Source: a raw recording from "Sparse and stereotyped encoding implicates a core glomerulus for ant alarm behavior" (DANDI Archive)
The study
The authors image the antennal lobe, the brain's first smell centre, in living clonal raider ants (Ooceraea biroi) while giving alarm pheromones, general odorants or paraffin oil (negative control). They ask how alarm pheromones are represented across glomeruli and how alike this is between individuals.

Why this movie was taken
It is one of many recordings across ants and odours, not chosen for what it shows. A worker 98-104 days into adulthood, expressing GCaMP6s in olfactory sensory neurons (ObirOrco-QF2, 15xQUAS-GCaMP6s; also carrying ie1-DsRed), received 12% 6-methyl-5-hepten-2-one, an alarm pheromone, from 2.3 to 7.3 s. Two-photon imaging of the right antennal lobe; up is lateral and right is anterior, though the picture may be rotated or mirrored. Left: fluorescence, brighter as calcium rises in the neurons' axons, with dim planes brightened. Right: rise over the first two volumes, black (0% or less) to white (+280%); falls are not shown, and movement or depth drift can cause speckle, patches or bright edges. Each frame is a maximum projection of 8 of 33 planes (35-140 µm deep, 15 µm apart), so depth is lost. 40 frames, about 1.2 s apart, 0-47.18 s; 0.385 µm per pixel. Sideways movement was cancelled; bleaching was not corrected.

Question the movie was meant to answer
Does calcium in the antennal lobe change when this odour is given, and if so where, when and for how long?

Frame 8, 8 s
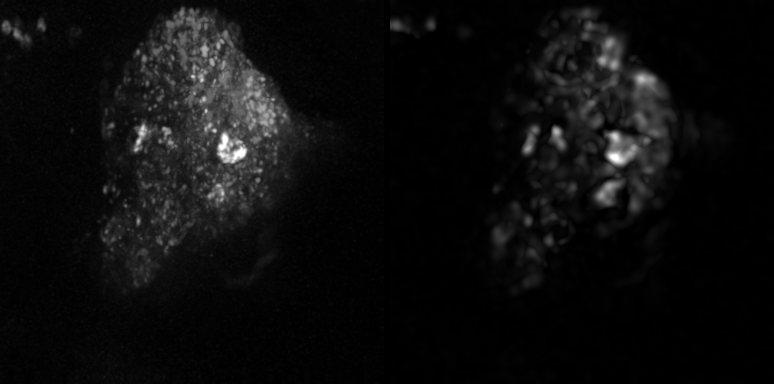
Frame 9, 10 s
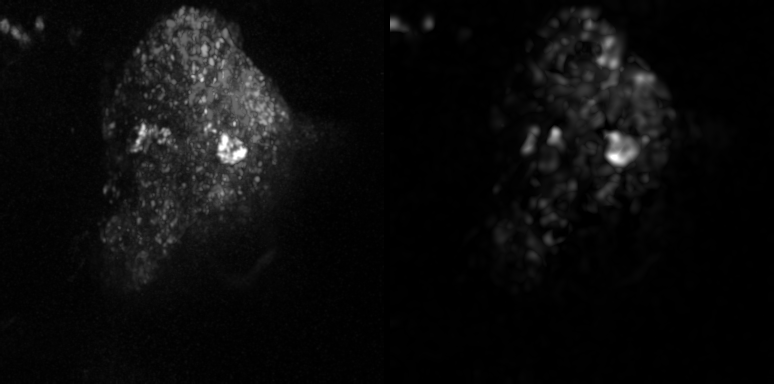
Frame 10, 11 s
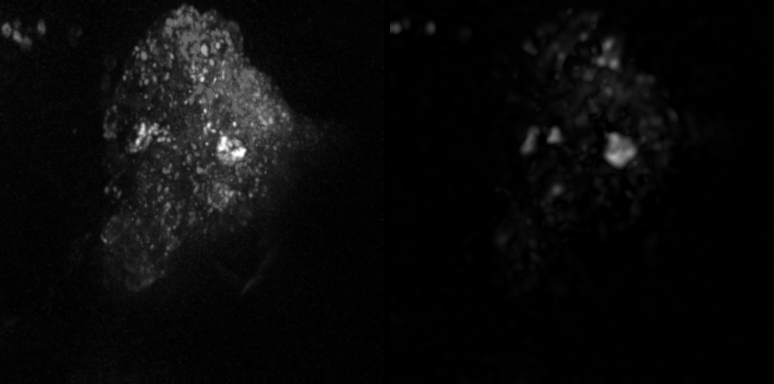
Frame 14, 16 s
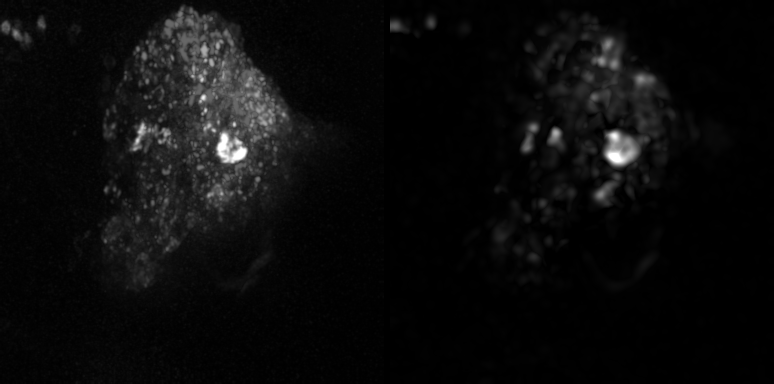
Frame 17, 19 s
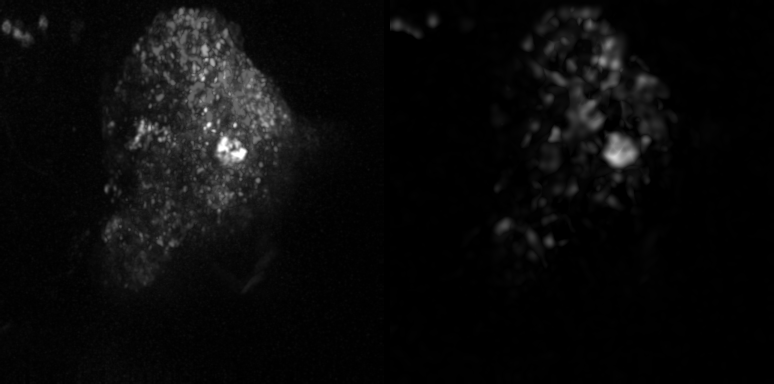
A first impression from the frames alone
Receptor terminals keep raised calcium for about 40 s after a 5 s alarm-pheromone pulse. Seen: one glomerulus-sized field reaches its early high just after odour offset (frame 8). It is still clearly raised in the last frame. At 30, 31 and 35 s (frames 26, 27, 30) nearly every other rise disappears and grains look close to their resting pattern, yet this field keeps its outline at roughly 85-120% above rest. Known: GCaMP6s decays over seconds at most, so the sensor alone should not hold a plateau this long. The notes say an alcohol response in the same ant mostly fades within about 30 s. Inference: receptor neurons of this type may fire tonically after the pulse, ketone may stay on the antenna, or the terminals may clear calcium slowly. A persistent alarm input could keep the ant aroused after the source is gone.

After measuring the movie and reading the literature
Five-second alarm odour, smell signal lasting forty seconds
In three of five recordings, from two of four ants, a 5 s puff of one alarm odour is followed by raised calcium in one small compartment of the ant's smell centre that is still high when the recording stops about 40 s later; whether leftover odour or the nerve cells themselves keep it up is not known.

Receptor neurons end in small glomeruli, and the question was whether one stays active long after a 5 s ketone pulse. The decisive tests are missing: there is no paraffin-oil movie, no odour-concentration trace, no spike recording and no 3D registration. What follows concerns calcium in rendered projections, and its cause is untested.

The lasting rise appears in 3 of 5 ketone movies, from 2 of 4 ants. In the main movie a compact field about 8 um across rises from 4-6% to 148% above rest at 8.5 s and is 148% at 47 s. In frames 26, 27 and 30, nearest the resting view, it stays at 85, 116 and 109% while the largest comparable patch elsewhere is 26% or less. Left-panel brightness over frames 25-40 is 2.03, 1.84 and 1.76 times baseline in the three movies, above every one of 206-231 control patches per movie (maximum 1.29). In the same ant, two fields driven by 4-methyl-3-hexanol return to about baseline by 35-43 s on the same measure, and the ketone field hardly responds. So the indicator alone is unlikely to hold the signal.

Several measurements cut against a stronger reading. The third 12% ant is drift-confounded and the single 3% ant shows no matching field. The field's dF/F grows with depth drift in all three positive movies (r -0.73 to -0.81). Extrapolating to no drift leaves 95% in the main movie but only 18 and 10% in the others, where drift and response rise together and the fit cannot separate them. A maximum projection of 8 planes can convert depth change into apparent brightening; it surely inflates the size, though I think it unlikely (about 10%) to have made the whole effect. The later climb in the main movie vanishes when frames are matched for depth. A climb after the nominal offset is clear in one ant only, from 28 to 93% over frames 7-12 at steady similarity.

Continued input is the leading account, either ketone lingering on the antenna or in the tubing, or slow receptor deactivation. Slow calcium clearance is now a stronger rival, because a flat hold does not need input. Lasting behavioural arousal is not tested.

The nearest opened paper, from the same laboratory, reports slower decline of a 3-hexanone response in PGb of old ants (PMC11265976). Prolonged receptor-axon calcium is an established class in flies (PMC5960692), and prolonged tonic responses occur in ant projection neurons (PMC2841603). What may be new is this odour and field held to the end of recording, but the source paper could not be opened and may plot it. I judge the observation sound in this movie, repeated in one other ant, and the mechanism open.

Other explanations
1. Ketone lingering on the antenna or in vial, valves or manifold (about 40%, part of continued drive). For: late rise; only this odour. Against: carrier air flows constantly in the laboratory's later study. Hexanol fades, but may clear differently. No concentration trace: untested. (I withdraw the argument from the fading left field; it vanishes in low-drift frames, so it may be drift itself.)
2. Slow receptor or transduction deactivation, tonic firing (about 20%). For: confined to one field. Against: nothing direct; no spikes.
3. Slow calcium clearance in these terminals (about 15%, raised). For: main shows no drift-matched climb, so hold without input fits it. Against: one ant climbs for about 6 s after offset at steady depth.
4. Depth drift as whole cause (about 10%; certain as a contributor to size). For: r -0.73 to -0.81; extrapolation to 10-18% in two movies. Against: near-baseline frames of main, left ratio beyond all 206-231 control patches in three movies, same place in two trials. It probably explains the third 12% ant (r -0.96, left panel 0.99 late).
5. Spontaneous activity or arousal unrelated to odour (about 8%). For: only two baseline volumes, onsets differ between trials. Against: 3 of 3 positive movies begin at 5-9 s.
6. Vehicle or airflow response (about 5%). Against: hexanol trial gives none here (1 movie). Paraffin oil not available.

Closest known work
Nearest opened: PMC11265976 (Hart 2024, same laboratory; passages). Same: GCaMP6s in receptor axons, 5 s odour, one ketone response (3-hexanone in PGb) that 'declined more slowly in old versus young ants'. Differs: this ketone is not in its panel, other glomerulus/odour pair, and the passages read report no response held for 40 s. Left as new, subject to the unread source paper: a response to 6-methyl-5-hepten-2-one in one field held to the end of recording.
- PMC10334690 (Hart 2023, source): tried, not readable.
- PMC2841603 (Camponotus fellah, passages). Same: ant lobe; some responses peak after the stimulus or have a prolonged tonic component. Differs: projection neurons, 1 s pulses, seconds.
- PMC5960692 (Drosophila, passages). Same: 'prolonged' stimulus-outlasting calcium is a recognised class in receptor axons. Differs: fly, 10 s odours, photoionisation check and suction.
- PMC6814364 (passages): cites odour-specific slow deactivation in fly Obp83a/b mutants; possible mechanism, spikes, fly.
- PMC9941220 (passages): clonal raider ant blend is 4-methyl-3-heptanone and 4-methyl-3-heptanol; no match for this ketone.
- PMC3414785 (Esterase-6): abstract only.

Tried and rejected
- Drift as whole cause: not supported in main; in the other two positive movies opposed by the left-panel control patches but not excluded by regression.
- A general 'still climbing' claim: narrowed after drift matching; absent in main, modest in the same ant's second trial, clearest in one ant.
- Projection or display: maximum over planes plus dF/F maximum can turn depth change into a rise and mix planes; saturation clips peaks. The left panel also doubles, but it too is a maximum projection with dim planes brightened, so this is not fully independent. Averaging is not involved; the excerpt is all 40 volumes, but 8 of 33 planes.
- Repeated frames: none. Bleaching: wrong direction (surround 0.86-0.91).
- Third 12% ant as replicate: rejected; right panel reaches 93% but left panel is 0.99 late.
- 3% ant: early speckle plus flickering patches, 55% or less by patch mean, e.g. at (263, 186) and (180, 129); late left ratio up to 1.41 at (168, 131). None matched to this field. A late or weak response there is not excluded.
- Small left field as second persistent field: rejected, about 2% in frames 26 and 30, 3% in 27.
- Hexanol: this field once 31% (frame 6) and 22% (frame 39); hexanol right-panel values rise again at the end (one field 28 to 92%) with drift, left panel stays near 1.

